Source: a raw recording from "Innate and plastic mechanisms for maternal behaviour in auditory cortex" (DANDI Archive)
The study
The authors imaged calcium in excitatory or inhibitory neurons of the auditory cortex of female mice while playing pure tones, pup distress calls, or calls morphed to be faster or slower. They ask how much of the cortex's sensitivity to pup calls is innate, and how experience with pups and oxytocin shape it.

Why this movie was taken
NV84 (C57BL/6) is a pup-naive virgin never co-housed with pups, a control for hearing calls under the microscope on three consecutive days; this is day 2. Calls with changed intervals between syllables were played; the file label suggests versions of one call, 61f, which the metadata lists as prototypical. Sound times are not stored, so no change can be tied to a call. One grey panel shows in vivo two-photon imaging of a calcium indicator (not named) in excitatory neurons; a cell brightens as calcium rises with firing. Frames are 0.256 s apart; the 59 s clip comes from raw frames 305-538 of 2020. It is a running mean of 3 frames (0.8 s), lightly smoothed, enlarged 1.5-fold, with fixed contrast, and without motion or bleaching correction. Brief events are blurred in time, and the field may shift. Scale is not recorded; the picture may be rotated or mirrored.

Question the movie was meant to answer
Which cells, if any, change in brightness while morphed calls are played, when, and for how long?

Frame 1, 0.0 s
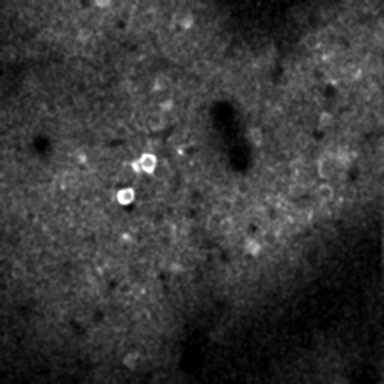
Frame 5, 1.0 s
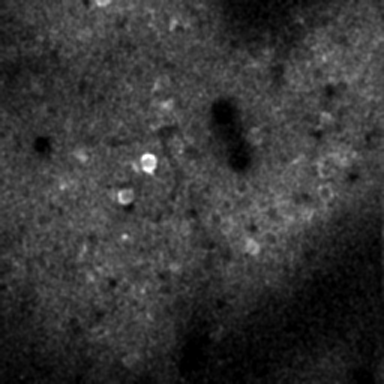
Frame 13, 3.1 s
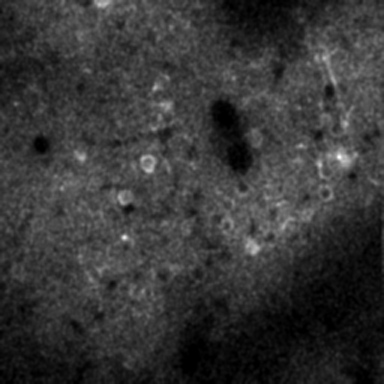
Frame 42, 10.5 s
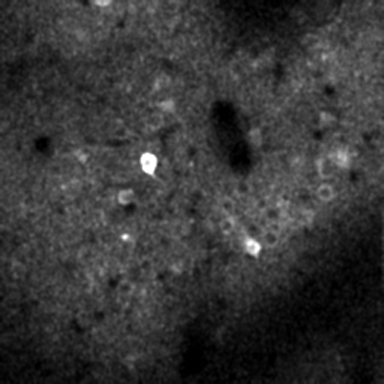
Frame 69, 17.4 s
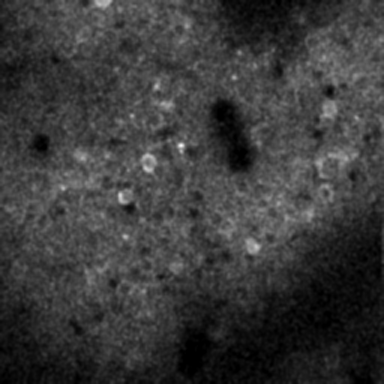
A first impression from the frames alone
A spot on a process lights before the lower neuron's burst, and the same place was lit when that neuron was loaded at the start. Seen: at 17.4 s the spot is already bright while the lower soma is only slightly above rest. By 17.9 s the soma is saturated, a second bead and a fork past the upper neuron show, and at 18.4 s a short process leaves the soma toward the fork. A spot at essentially the same place is bright at 0.0 s, with the lower neuron bright, and both fade by 1.0 s. I see no comparable light there in the other sheet frames, including the upper neuron's strong bouts. Inference: the fork probably belongs to the lower neuron or to an axon that drives it. The lead suggests calcium entering a distal dendrite or bouton before the soma fires hard, not only back-propagation. The notes treat ownership as open and do not link the two times. The spray on the other side may still belong to another cell.

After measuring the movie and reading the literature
Bright bead lights before a neighbouring neuron's burst
In a mouse's hearing cortex a tiny bead lit about half a second before a nearby nerve cell's strong burst, but this order was seen in only one of two timed events, and three of the cell's six bursts came with no bead, so the bead cannot be called a trigger for that cell.

A bright spot to the upper right of a pair of neurons lights before the lower neuron's largest burst in this clip. The first reader proposed calcium entering a distal dendrite or bouton before the soma fires. The tests that would settle this, tracing the process and using sound times and the full raw recording, could not be run, and the repeats available speak against a fixed lead.

What is seen. Undoing the three-frame average, one bead appears alone at raw frame 69. A second bead 6 px below it and several separate beads follow at 70. The soma, a short process and the left spray jump together at 71. In this event the bead leads the burst by about half a second. The soma may already rise faintly at 69, but that depends partly on a low reference frame and is not secure. The link to the start of the clip is partly right: only the lower bead is clearly lit there, and its onset was not filmed.

What the repeats say. The lead held in 1 of 2 timed events. On the previous day the matching beads lit once, also with this neuron, but the soma jumped one to two frames first, with coarser averaging. In a second same-day recording of nearly the same plane, none of three bursts from rest and none of five re-rises had a clear bead signal, although a quarter-size copy of the main event would have reached 5 sd. Two weak hints there, near onsets 47 and 133, were not above what occurs elsewhere or in fixed regions. So the pair lit in 3 of 6 bursts from rest, and it is not needed for bursting.

What is inferred. The event involves many elements within three frames, and three other beads lit at frame 70 light again later with this soma at rest, so those belong elsewhere. By extension the leading pair probably lies on another cell's process, about 55%. Against this, all 3 clear events of the pair came with this soma, which independent timing would rarely give; common drive could. Its own thin process remains the main rival, about 27%. A trigger of either kind gets about 15%.

The nearest paper opened, PMC6821494, finds that most dendritic transients coincide with global events and isolated ones are rare. What remains new is one unassigned bead pair with one unrepeated order. The record says nothing on it, and the source paper could not be read. The result covers one neuron in one mouse.

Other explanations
(a) Own dendrite or axon of the lower neuron, lit by first weak spikes and then the burst: about 27%. For: 3 of 3 bead events with the soma; soma-first order on day 1; possible faint soma rise at raw 69; thin compartments can brighten more than a soma (established knowledge). Against: 3 of 6 bursts from rest without beads, two of them with clip-level soma signals; no continuous trace from soma to the pair; the two beads, 6 px apart, rise one frame apart. A small depth change could excuse the misses.
(b) Local dendritic or spine calcium in this neuron that helps trigger the burst: about 8%. For: one clear two-frame lead; the early soma rise is not secure, so a silent soma is possible. Against: n=1 of 2 timed events, reversed on day 1, bursts without it.
(c) Bouton that drives this neuron: about 7%. For: bead shape and timing. Against: the lag is far longer than one synapse, bursts occur without it, no contact shown.
(d) Artefact of motion, averaging or raster order: about 3%. See tried_and_rejected.

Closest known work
Nearest opened: PMC6821494 (passages), soma, dendrites and spines imaged together in mouse motor cortex at 15 Hz. Most dendritic transients coincide with global events; isolated ones are rare. Same: a small compartment active with or around a soma. Differs: compartments assigned to known cells, faster imaging. Left as new here: only one unassigned bead pair with a half-second lead in auditory cortex.
PMC6974354 (passages): branch-specific transients under 3% in V1 layer 5; warns that signals can be mistaken for local. Differs: traced neurons, layer 5.
PMC6664352 (passages): review; boutons light with spikes and vary more than 10-fold within one neuron. In the passages read, no bead-before-soma lead.
PMC13475495 (passages): in hippocampal CA3, fast dendritically initiated calcium spikes often precede a general increase in activity. Closest to the first reader's idea; other region, slower time scale, known ownership.
PMC9233502 (abstract only, not opened): tuft and basal dendrites of auditory cortex layer 2/3 after fear learning; the abstract does not treat onset order.

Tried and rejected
- Averaging: a 3-frame mean spreads a rise by one frame each way. Differencing removes this, and the two-frame lead stays.
- Projection: nothing indicates one in the metadata, but a single plane also hides out-of-plane links, so ownership cannot be read from it.
- Excerpting: the clip is raw frames 305-538 of 2020; it cuts off the onset of the first event and limits the count.
- Motion: under 1 px in the main clip. Raster: a 51 px offset is at most about 34 ms.
- Soma clipping: affects peak and duration, not the onset; neither was used.
- My own corrections: I first counted four main episodes in 205; the rise at 175 starts from a raised level, so it is three from rest plus five re-rises. I first treated the faint soma rise at 69 as secure; a check weakens it. In the main clip a soma re-rise at 91 also came without the pair.
- Day 1 looked at first like beads without the soma; tracing showed the soma active.
- The spray's owner is left open: in 205 it lit at 180-184 during soma activity, not at the stronger onset at 133.

